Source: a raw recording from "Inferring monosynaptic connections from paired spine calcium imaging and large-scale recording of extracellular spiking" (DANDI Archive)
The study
Neurons from embryonic Wistar rat cortex are cultured on high-density microelectrode arrays of 26,400 electrodes. Calcium in dendrites and spines is imaged while about 1,000 electrodes record spiking across the network. The study asks whether the neuron driving a given spine can be identified by matching the spine's calcium signal to recorded spike trains.

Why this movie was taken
It is one of many paired recordings in the collection (culture 3443), not chosen for what it shows. Activity is spontaneous; no stimulus or drug is recorded. One grey panel shows the whole field, a single spinning-disk confocal plane. The calcium indicator is not named; cell bodies, dendrites and spines brighten when calcium rises. Any faint regular background grid is the chip's electrodes. Electrodes simultaneously recorded 114 sorted units, not necessarily the cells in view. Imaging was at 9.8 frames/s; three raw frames are averaged per movie frame (about 0.31 s each), giving 180 frames over 0 to 54.92 s, an excerpt (raw frames 180-719 of 1965). Pixels are binned 2x2, which with the averaging limits fast or spine-sized detail. Contrast is fixed, gamma 0.6; motion and bleaching are uncorrected. The scale is not recorded, and the picture may be rotated or mirrored.

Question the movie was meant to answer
Does calcium in the imaged neurons and their dendrites and spines change during spontaneous activity, where and when, and how does it relate to the simultaneously recorded spiking?

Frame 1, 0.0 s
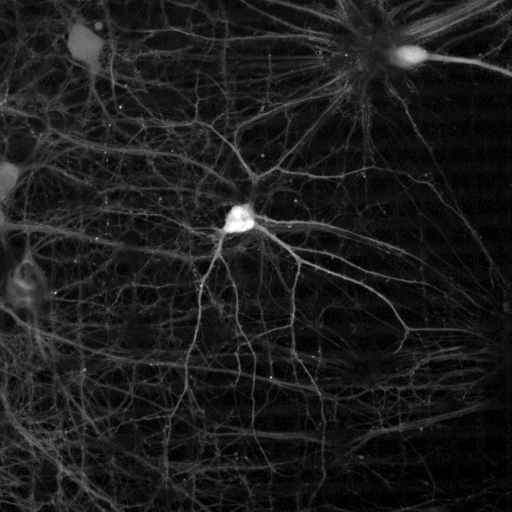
This is a living network of rat cortical neurons that has wired itself on an electrode array. A brightly labelled neuron at the centre sends long, branching dendrites through a dense mesh of thinner neurites from other cells. Several dimmer cell bodies lie toward one side, and thick neurite bundles converge on a dark hub, probably a clump of unlabelled or out-of-plane cells, beside another bright neuron with a single stout process.

In cortical neurons generally, presynaptic spikes release glutamate onto spines, where NMDA receptors and voltage-gated channels admit calcium. A neuron's own spikes open calcium channels in its soma and back-propagate into its dendrites. Pumps and exchangers then clear the calcium over hundreds of milliseconds or longer. The experiment asks which spikes, recorded by the electrodes below, match which calcium events: local ones suggest synaptic input, cell-wide ones suggest firing.

One frame gives only a starting level. The central soma far outshines its neighbours, but that could reflect more indicator or raised resting calcium as easily as recent firing. One dim neuron has a darker centre inside a brighter rim, consistent with indicator excluded from its nucleus. Its dendrites and the surrounding mesh are faintly and fairly evenly lit, with scattered bright puncta that may be spines, boutons or indicator aggregates; only changes over time can tell.

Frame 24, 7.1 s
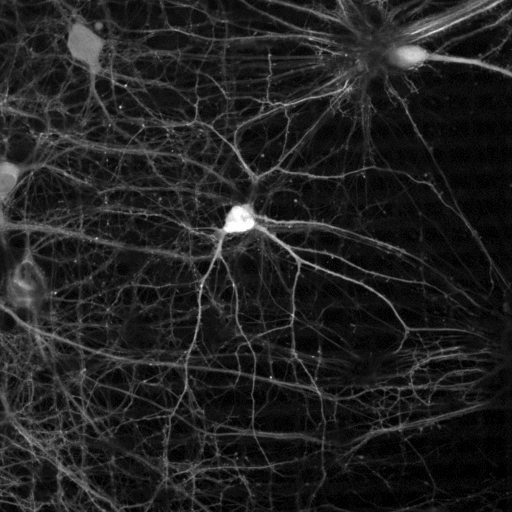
The network fires together in brief bursts. Calcium jumps across the field at 0.3 s, clears over about a second and a half, and rises again from 3.4 s to a peak at 3.7 s in neurites, thick bundles and cell bodies at the edge. Most has gone by 4.6 s, and by 7.1 s a third rise is well under way. The neuron with the stout process joins in: calcium signal in its process gains about 80% at 0.3 and 3.7 s, although its bright soma gains only about a third and decays slowly. The unlabelled background does not brighten, which argues against an illumination change.

Recurrent excitation probably recruits many cells at once, with spikes opening voltage-gated channels and glutamate opening NMDA receptors. The central neuron takes part too. Its dendrites roughly double in brightness with each full burst, and the unclipped part of its soma gains about a third.

Smaller events come between bursts. At 2.8 s the central neuron's dendrites and the hub fibres rise by about a quarter while the edge neuron stays quiet, and at 6.1-6.7 s the central neuron and the ringed cell below the edge neuron climb ahead of the third rise. Some cells therefore become active before the rest. Full synchrony makes it hard to assign a spine's signal to one presynaptic cell; the spike trains themselves are not visible here.

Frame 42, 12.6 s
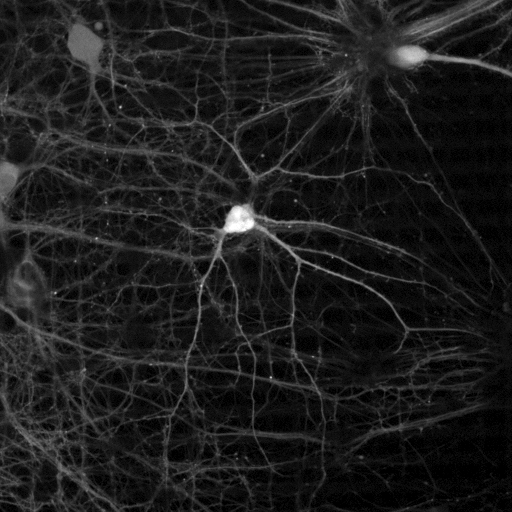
The network completes the burst that was rising at 7.1 s and fires another of about the same size. Calcium peaks at 7.4 s and fades by 8.9 s, then climbs within one movie frame at 9.8 s through the mesh, the thick bundles and the cell bodies at the edge. Most neurites are close to baseline by 10.7 s, while the edge soma is still clearly raised. This fits faster clearance in thin processes, whose large membrane area relative to volume favours pumps and exchangers. At 12.6 s calcium is rising again, by about 30% in the mesh and the central neuron's dendrites and somewhat more in the hub fibres, so another burst is starting.

Every cell in view joins both bursts. The central neuron's dendrites roughly double in brightness, a smaller relative gain than in the mesh, while its soma and that of the stout-process neuron gain less and decay over about a second. A dense load of indicator that partly saturates and buffers calcium could explain such small, slow signals in the brightest cells, as could their large volume.

The thin neurite beside the upper edge neuron rises and falls with the mesh, so it gives no sign of firing out of step. Short-term synaptic depression or slow potassium currents probably help end each burst.

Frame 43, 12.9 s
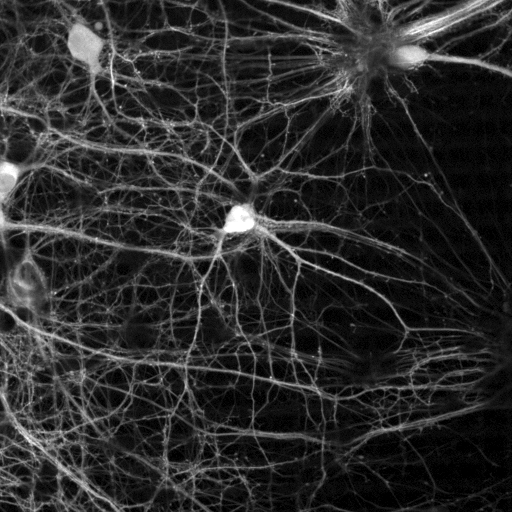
The network ignites another collective burst, and most of the calcium rise falls within a single 0.31 s movie frame. Thin mesh neurites, thick bundles and the fibres around the hub all brighten together, so any spread from an initiating site is too fast to order here. Bursts have now peaked at about 0.3, 3.7, 7.4, 9.8 and 12.9 s. This roughly three-second rhythm fits recovery of synapses or excitability between bursts, though the frames cannot say which.

The neuron at the edge gives the clearest somatic response: its cytoplasm brightens sharply, about fourfold over rest, around a rounder, dimmer nucleus. Calcium probably enters through the plasma membrane during a volley of spikes and reaches the nucleus later. The upper neuron rises about threefold.

The ringed cell below the edge neuron also triples in brightness, and the central neuron's dendrites more than double, so both fired or received strong input. The stout-process neuron brightens by about a third in its soma and by some 80% in its process. The smaller relative gains of the two brightest cells probably reflect high resting fluorescence or a near-saturated indicator rather than weak firing.

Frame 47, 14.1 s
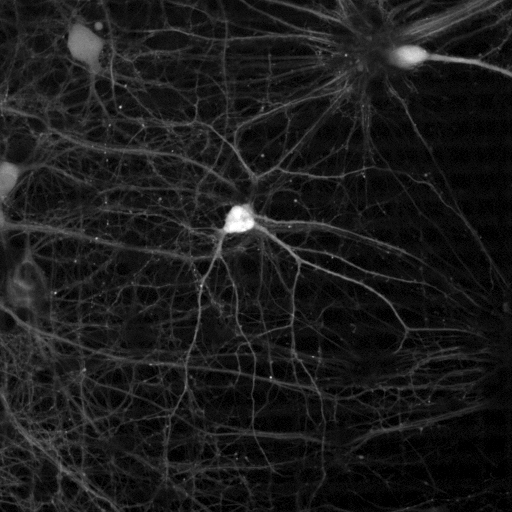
The burst has ended, and the network is clearing its calcium with no new ignition by 14.1 s. Thin neurites and thick bundles lose most of their signal by about 13.5 s and then fade more slowly. A fast fall followed by a slower tail fits calcium extrusion and uptake into stores, blurred by the indicator's own unbinding, once spiking has stopped.

The edge neuron's bright cytoplasmic rim fades until its cytoplasm and nucleus look nearly alike from about 13.5 s. Its nucleus therefore was not simply devoid of indicator; the rim marked a transient excess of cytoplasmic calcium. The ringed cell falls from about three times its resting level almost to baseline, confirming that it shared the burst.

The central neuron's dendrites also return to within a few percent of rest. They stand out against the dim mesh because their resting signal is high, probably from more indicator or resting calcium. The brightest somata clear most slowly, and the stout-process neuron still holds about half of its rise at 14.1 s. Many puncta keep a constant contrast while nearby neurites fade, so they are more likely aggregates or other steady sources than active spines.

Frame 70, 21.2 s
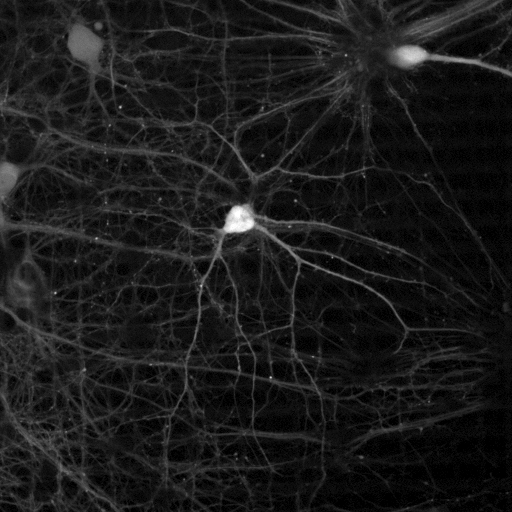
The network keeps bursting, but different cells dominate different episodes. Calcium sinks by 15.0 s, edges up at 15.3 s in the central neuron and the ringed cell, then climbs through the whole field to a peak at 16.0 s, with the edge neuron's bright cytoplasmic rim around its nucleus. It is falling by 16.6 s and low by 17.8 s.

At 18.4 s a weaker burst spreads across most of the field. The ringed cell and the hub fibres more than double and the central neuron's dendrites gain about three quarters, whereas the edge neuron reaches less than a third of its usual response. Only about a second later, at 19.3-19.6 s, the balance reverses: the edge neuron, upper neuron, bundles and mesh respond fully while the ringed cell manages only a modest rise. Some cells evidently fired strongly in the first burst and had probably not recovered for the second, though I cannot say whether the first recruited the second.

By 21.2 s calcium is low again almost everywhere. A fine beaded branch below the central neuron brightens alone at 20.9-21.2 s, by nearly a third above its level at 20.6 s, while neighbouring neurites keep fading. Such private activity and such differences in recruitment give spike matching something to distinguish.

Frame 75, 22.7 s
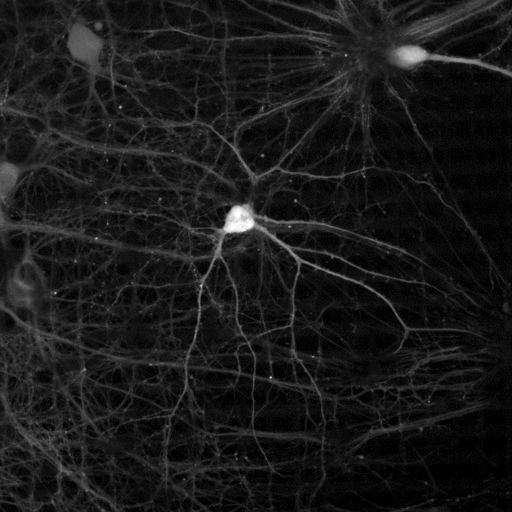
The network is in a quiet gap between bursts, still clearing calcium from the episode near 19.6 s and with no new ignition by 22.7 s. The edge neuron's soma dims gradually across the interval, while the thick bundles and mesh, already low at 21.2 s, fade only slightly more. This again fits slower clearance from a large cell body, whose small membrane area relative to volume limits extrusion, than from thin processes. Synapses and excitability are probably recovering meanwhile, but that cannot be seen here.

The gap is not silent for every cell. At 21.8-22.4 s the central neuron's dendrites rise by about a fifth above rest, and the ringed cell and the stout process rise slightly too, while the mesh and the edge neuron show nothing. By 22.7 s this has begun to subside without setting off a burst. A few spikes, or synaptic input below the level that recruits the network, would produce such a small event in a few cells.

The fine beaded branch below the central neuron, raised at 21.2 s, has faded to its resting level by 22.7 s. Its neighbours had already finished clearing when it brightened, so this was separate activity in that process rather than calcium left over from the burst.

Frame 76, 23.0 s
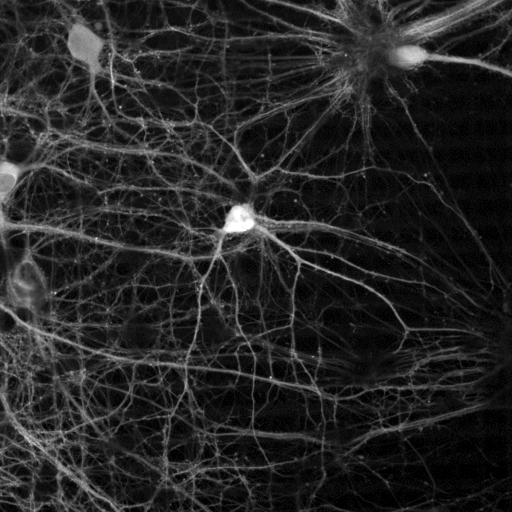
The network ignites another collective burst about 3.4 seconds after the 19.6 s peak, ending the quiet gap. Calcium rises within one movie frame in the mesh, the thick bundles and the fibres around the hub, so no leading site can be identified. So fast a rise from a low baseline fits many neurons firing together, probably through recurrent excitation.

The edge neuron's cytoplasm again brightens sharply around its dimmer nucleus, as expected if calcium enters across the plasma membrane and reaches the nucleus later. The upper neuron's soma and dendrites rise together, suggesting it fired too. The ringed cell more than doubles, and the central neuron's dendrites gain nearly 90%, proportionally less than the mesh but clearly more than in the small event of the gap. The stout-process neuron also responds, its process brightening by about half and its soma by less.

Small knobs and beads light up along fine neurites near the upper and edge neurons. Absent or faint a frame earlier, they are probably active boutons or spines, unlike the steady puncta, which hardly change.

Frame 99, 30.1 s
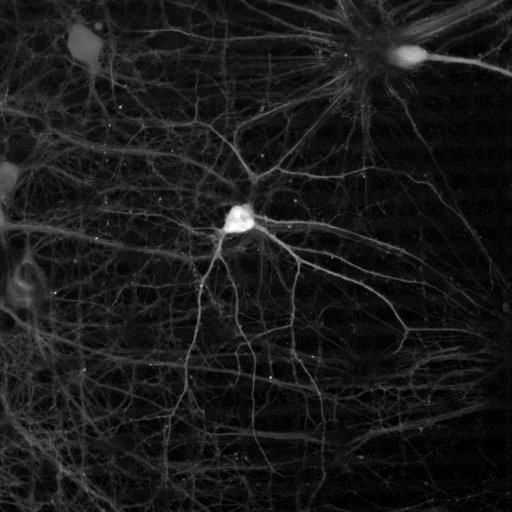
The network fires one more collective burst, then falls into its longest quiet spell so far. Calcium from the 23.0 s burst has largely cleared from the mesh by 24.2 s, then rises from 25.5 s to a peak at 25.8 s in the mesh, bundles and edge neuron, whose cytoplasmic rim reappears. That is only about 2.5 s after the last burst, so the three-second rhythm is loose.

Clearance follows, fast in thin neurites and slower in the edge neuron's soma, which is still bright at 26.4 s and dims steadily to 30.1 s without any further burst. The closely spaced bursts may have left synapses more depleted or slow potassium currents stronger, but chance failure of ignition is equally possible.

The quiet spell contains selective activity. At 28.5-28.8 s the ringed cell brightens by about half together with its descending dendrites, and the central neuron's dendrites gain about a quarter, while the mesh and the edge neuron stay flat. Both cells remain slightly raised for more than a second, which suggests a few separate spikes. No burst follows within that time, so activity in these two cells is not enough to ignite the network, though they may share an input or a connection.

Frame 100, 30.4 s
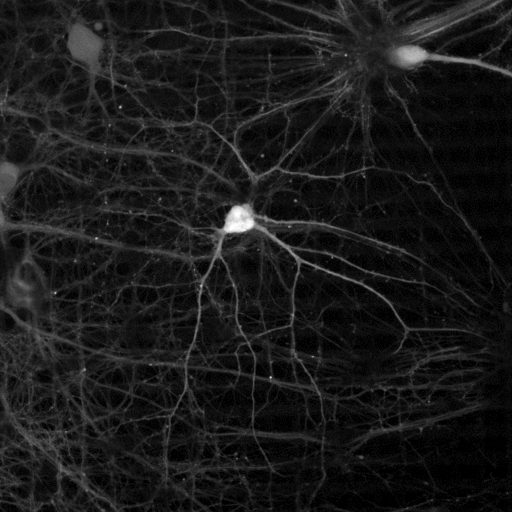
The network's quiet spell may be breaking nearly five seconds after the 25.8 s burst, as calcium begins to rise in a few thin neurites. Within one movie frame, fine beaded branches between the hub and the central neuron become more distinct, along with some fibres and bundles around the hub. Most of the mesh is still flat, the edge and upper neurons' somata do not rise, and no bright cytoplasmic rim appears.

This fits either the first moments of a burst or activity confined to a few axons and dendrites. A few spikes would raise calcium sooner in thin processes than in a large soma. The central neuron's main dendrites and the stout-process neuron stay steady, and the ringed cell is losing the calcium of its own earlier event, so this time the first active processes belong to cells near the hub rather than to these neurons. The rise is only about a tenth above rest in the hub fibres, but it is confined to one region, which a focus shift across the field would not produce. Whether a full burst follows is still open.

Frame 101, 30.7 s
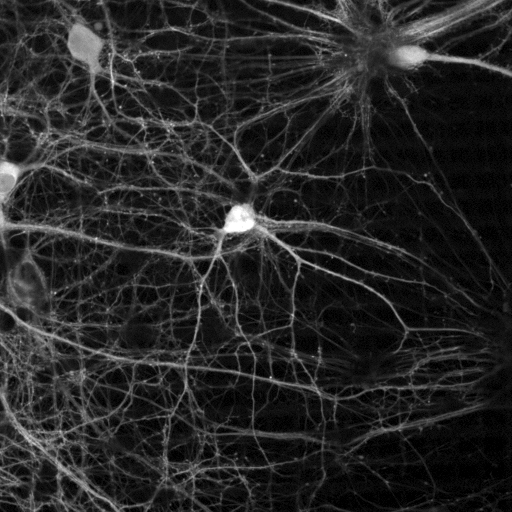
The network has now ignited fully, so the faint rise in fine neurites near the hub at 30.4 s was most likely the leading edge of a burst rather than isolated activity. Within one movie frame calcium climbs through the mesh, the thick processes and the fibres around the hub. The edge neuron's cytoplasm brightens sharply around its dimmer nucleus, and the upper neuron's soma and dendrites rise together. A few early spikes probably recruited the rest through recurrent excitation, after a gap of about five seconds that gave synapses and excitability time to recover.

Small knobs light up along dendrites near the upper neuron, probably spines or boutons in contact with them. One thick "bundle" below the edge neuron now looks like a single dendrite tapering from a cell body at the field edge, which corrects my earlier label.

The central neuron's dendrites double in brightness within the same frame, although they were steady at 30.4 s, so they joined this burst without leading it. The stout-process neuron's process gains about two thirds, with a smaller rise in its bright soma.

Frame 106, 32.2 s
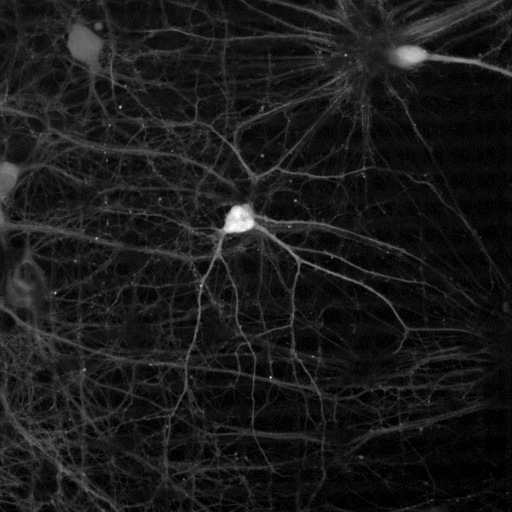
The network has stopped firing together, and its cells are clearing the calcium from the 30.7 s burst. Calcium is already falling by 31.0 s, so the collective spiking was probably a brief volley, over within a few hundred milliseconds. The fall is steepest up to about 31.3 s and then flattens, with no second ignition by 32.2 s.

Fine beaded neurites and the small knobs near the upper neuron lose their calcium first, leaving smoother, thicker dendrites as the main visible structures. This again fits quick extrusion from small compartments. The knobs' fading supports their being active spines or boutons, whereas isolated puncta stay bright and are probably steady sources. The edge neuron's bright cytoplasmic rim fades toward its nuclear level by about 31.6 s, as cytoplasmic calcium is removed and probably equilibrates with the nucleus.

The central neuron's dendrites lose about three quarters of their rise by 31.3 s and reach rest by 31.9 s, so they clear almost as fast as the edge neuron's cytoplasm. The stout-process neuron is slower: its soma stays near its peak at 31.0 s and needs until about 32 s to settle, as expected of a cell whose large volume or dense indicator prolongs the signal.

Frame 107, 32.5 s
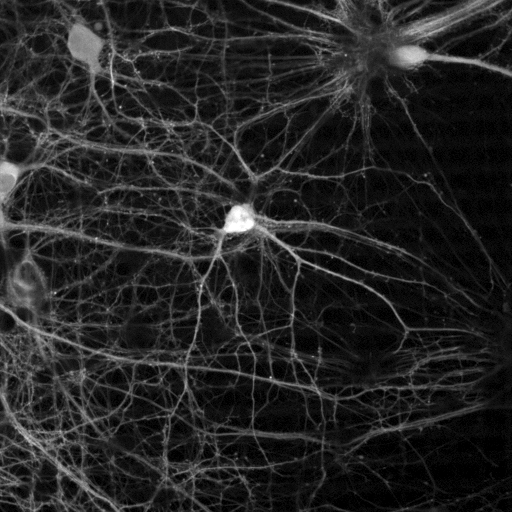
The network ignites again only about 1.8 s after the 30.7 s burst, the shortest gap so far between two full bursts. Within one movie frame calcium climbs through the mesh, the tapering dendrites and the fibres around the hub. The edge neuron's cytoplasm again brightens sharply around its dimmer nucleus, so it probably fired a fresh volley.

The rise looks strong even though little recovery time has passed, so the previous burst cannot have exhausted synapses or excitability for long. After the five-second pause, synapses may have been well stocked, and calcium left in axon terminals could have boosted release. Bursts thus seem to cluster rather than keep a steady three-second beat.

The ringed cell and its process more than double in brightness, and the upper neuron's dendrites rise more clearly than its soma. The central neuron's dendrites gain about 80%, with small knobs showing along one branch, possibly spines or boutons touching it. The stout-process neuron joins in, its process rising by nearly half while its soma has only begun to climb.

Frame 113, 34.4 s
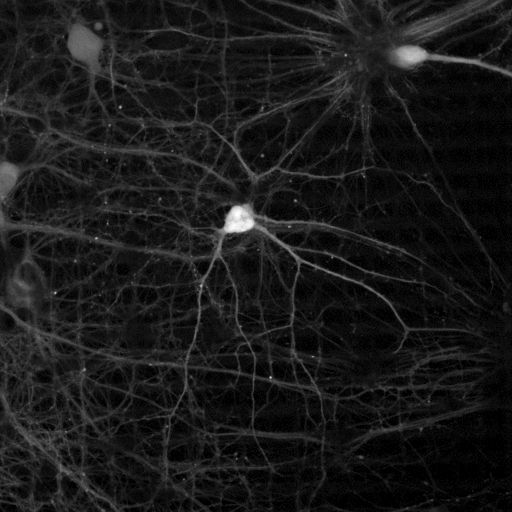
The network holds this burst slightly longer than the last, then stops firing together and clears its calcium, with no new ignition by 34.4 s. Calcium is still high at 32.8 s, whereas after the 30.7 s burst it was already falling one movie frame later. Either the volley lasted longer or it began late in the 32.5 s frame.

At 32.8 s the edge neuron's nucleus is gaining on its bright cytoplasm, and by 33.1-33.4 s the two are level, as expected if calcium reaches the nucleus after crossing the plasma membrane and leaves it more slowly. The ringed cell brightens most at 32.8 s, reaching about three times its resting level, and the central neuron's dendrites also peak then, while the finest neurites have begun to fade. Slower filling of larger compartments or later firing could explain this; either way, the central neuron took part.

Calcium falls steeply to about 33.4 s, then slowly. The edge soma lags behind thin neurites again. The stout-process neuron is also slow: its soma reaches its peak only at 32.8 s and fades gradually until about 34 s. A few beaded fibres beside the central neuron's dendrites remain visible, with no clear new event in them.

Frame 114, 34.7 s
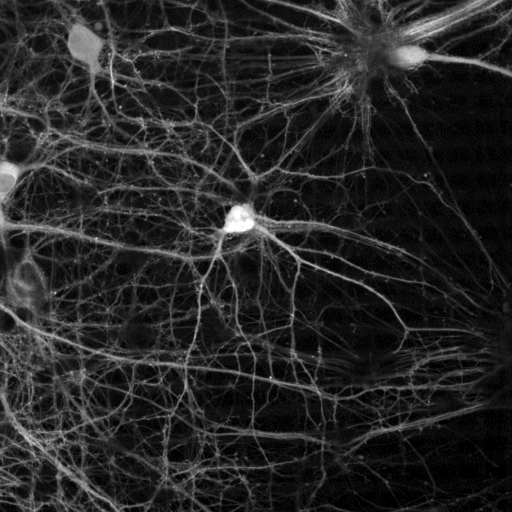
The network ignites a third field-wide burst in quick succession, about 2.2 s after the one at 32.5 s, ending the slow calcium decay seen at 34.4 s. Calcium jumps within one movie frame in the mesh, the tapering dendrites and the fibres around the hub. The rise again looks strong, so two recent bursts have not visibly weakened recruitment. In cortical cultures with inhibition blocked, series of bursts were modelled with short-term facilitation working against synaptic depression and slower cellular adaptation [PMC3795681]; something similar probably keeps this cluster going, though the frames cannot separate these.

The edge neuron's cytoplasm brightens around a nucleus that had nearly matched it, consistent with a fresh volley whose calcium has yet to reach the nucleus. The upper neuron's dendrites and a thin neurite beside it rise clearly, with many small knobs lighting up that are probably active spines or boutons. Several isolated puncta do not share this rise, supporting a steady source. The ringed cell doubles and the central neuron's dendrites nearly do so. The stout-process neuron's process gains about half, so every cell in view has now joined all three bursts.

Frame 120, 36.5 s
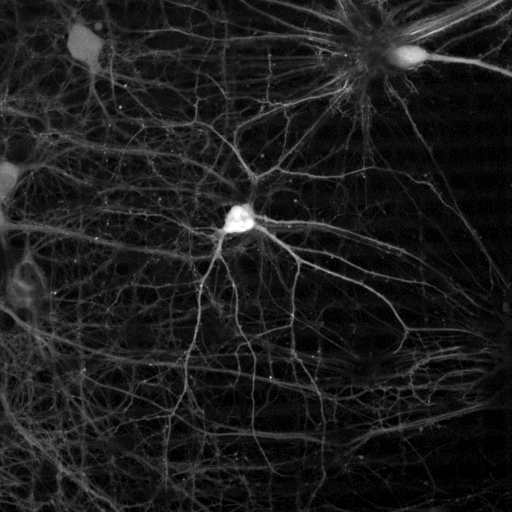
The network's third clustered burst ends and its calcium clears, then a smaller, uneven event begins at 36.5 s around the hub and the central neuron. Calcium stays fairly high at 35.0 s, and the edge neuron's nucleus draws level with its cytoplasm by about 35.3 s. Calcium falls steeply to about 35.6 s and then drifts lower until 36.2 s, again fitting a brief volley followed by extrusion and uptake.

At 36.5 s fibres around the hub gain about three quarters over rest within one movie frame, and neurites running from the hub toward the central neuron brighten as strongly. The central neuron's dendrites rise by about 40%, close to half of a full burst response, and its soma rises with them, so it probably fired or received strong input across its arbor. The ringed cell, the mesh and the thick dendrites gain less, and the edge neuron adds only a slight rise with no clear rim. The hub's cells are therefore at least as early as the central neuron. This could be a partial recruitment that dies out, or the leading edge of another burst caught part-way through a movie frame.

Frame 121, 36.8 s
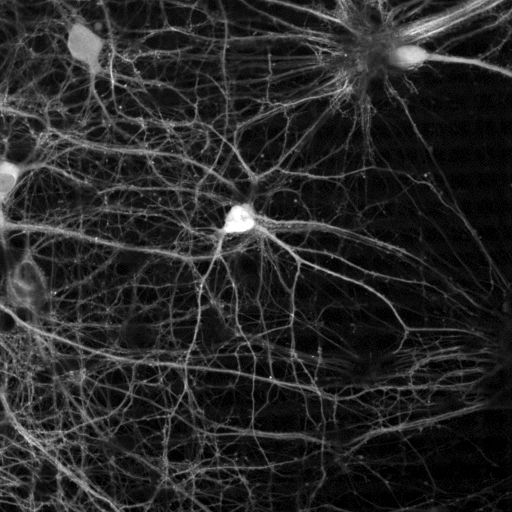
The network ignites a fourth field-wide burst, about 2.1 s after the one at 34.7 s, so the activity around the hub and the central neuron at 36.5 s came just ahead of it rather than standing alone. Within one movie frame calcium climbs in the mesh, the thick tapering dendrites that had stayed dim, and the fibres around the hub. The edge neuron's cytoplasm brightens sharply around its dimmer nucleus, consistent with a fresh volley.

The central neuron's dendrites rise further, from about 40% to nearly double their resting level. They and the hub fibres had covered over 40% of their rise by 36.5 s, whereas the edge neuron and the thick dendrites had covered about a tenth or less. The hub and the central neuron thus led by up to one movie frame. The central neuron may belong to an early-firing group, but a near-saturated indicator also makes a rise look early, and it could equally be following unseen leaders near the hub.

The upper neuron's soma more than doubles, and a thin neurite beside it lights up with its knobs. The stout-process neuron's process doubles the small rise it had already begun at 36.5 s.

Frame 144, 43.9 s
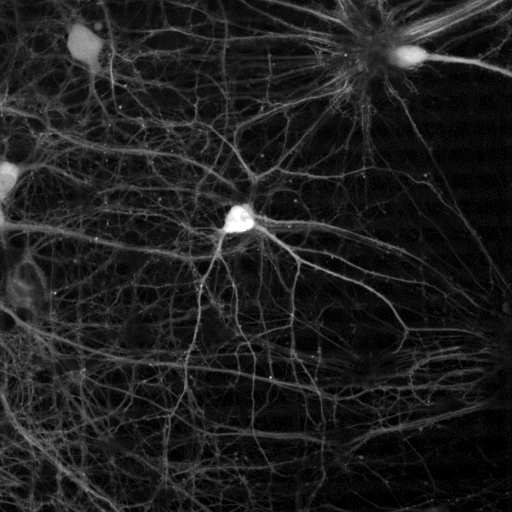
The network completes its run of closely spaced bursts, pauses, then fires two more. Calcium is low in the mesh by 38.0 s, and the edge neuron dims further to 39.3 s without any burst. After a small rise in the ringed cell at 39.9 s, the whole field ignites at 40.2 s and is low again by 41.4 s.

At 42.6 s the hub fibres gain about 70%, the ringed cell nearly 60% and the central neuron's dendrites about 40%, while the edge neuron barely rises and the mesh rises only weakly. This activity partly subsides at 43.0 s. A full burst then starts at 43.3 s and peaks at 43.6 s, when the central neuron, the edge neuron, the stout process and the mesh are all bright together. By 43.9 s all of them are falling, fastest in the mesh and central dendrites, while the edge neuron's nucleus has come close to its cytoplasm.

A partial event thus preceded the full burst by almost a second, with the hub, ringed cell and central neuron most active. That supports an early-firing group, probably linked to the hub fibres, though a common unseen driver remains possible, and the burst at 40.2 s showed only a small rise beforehand.

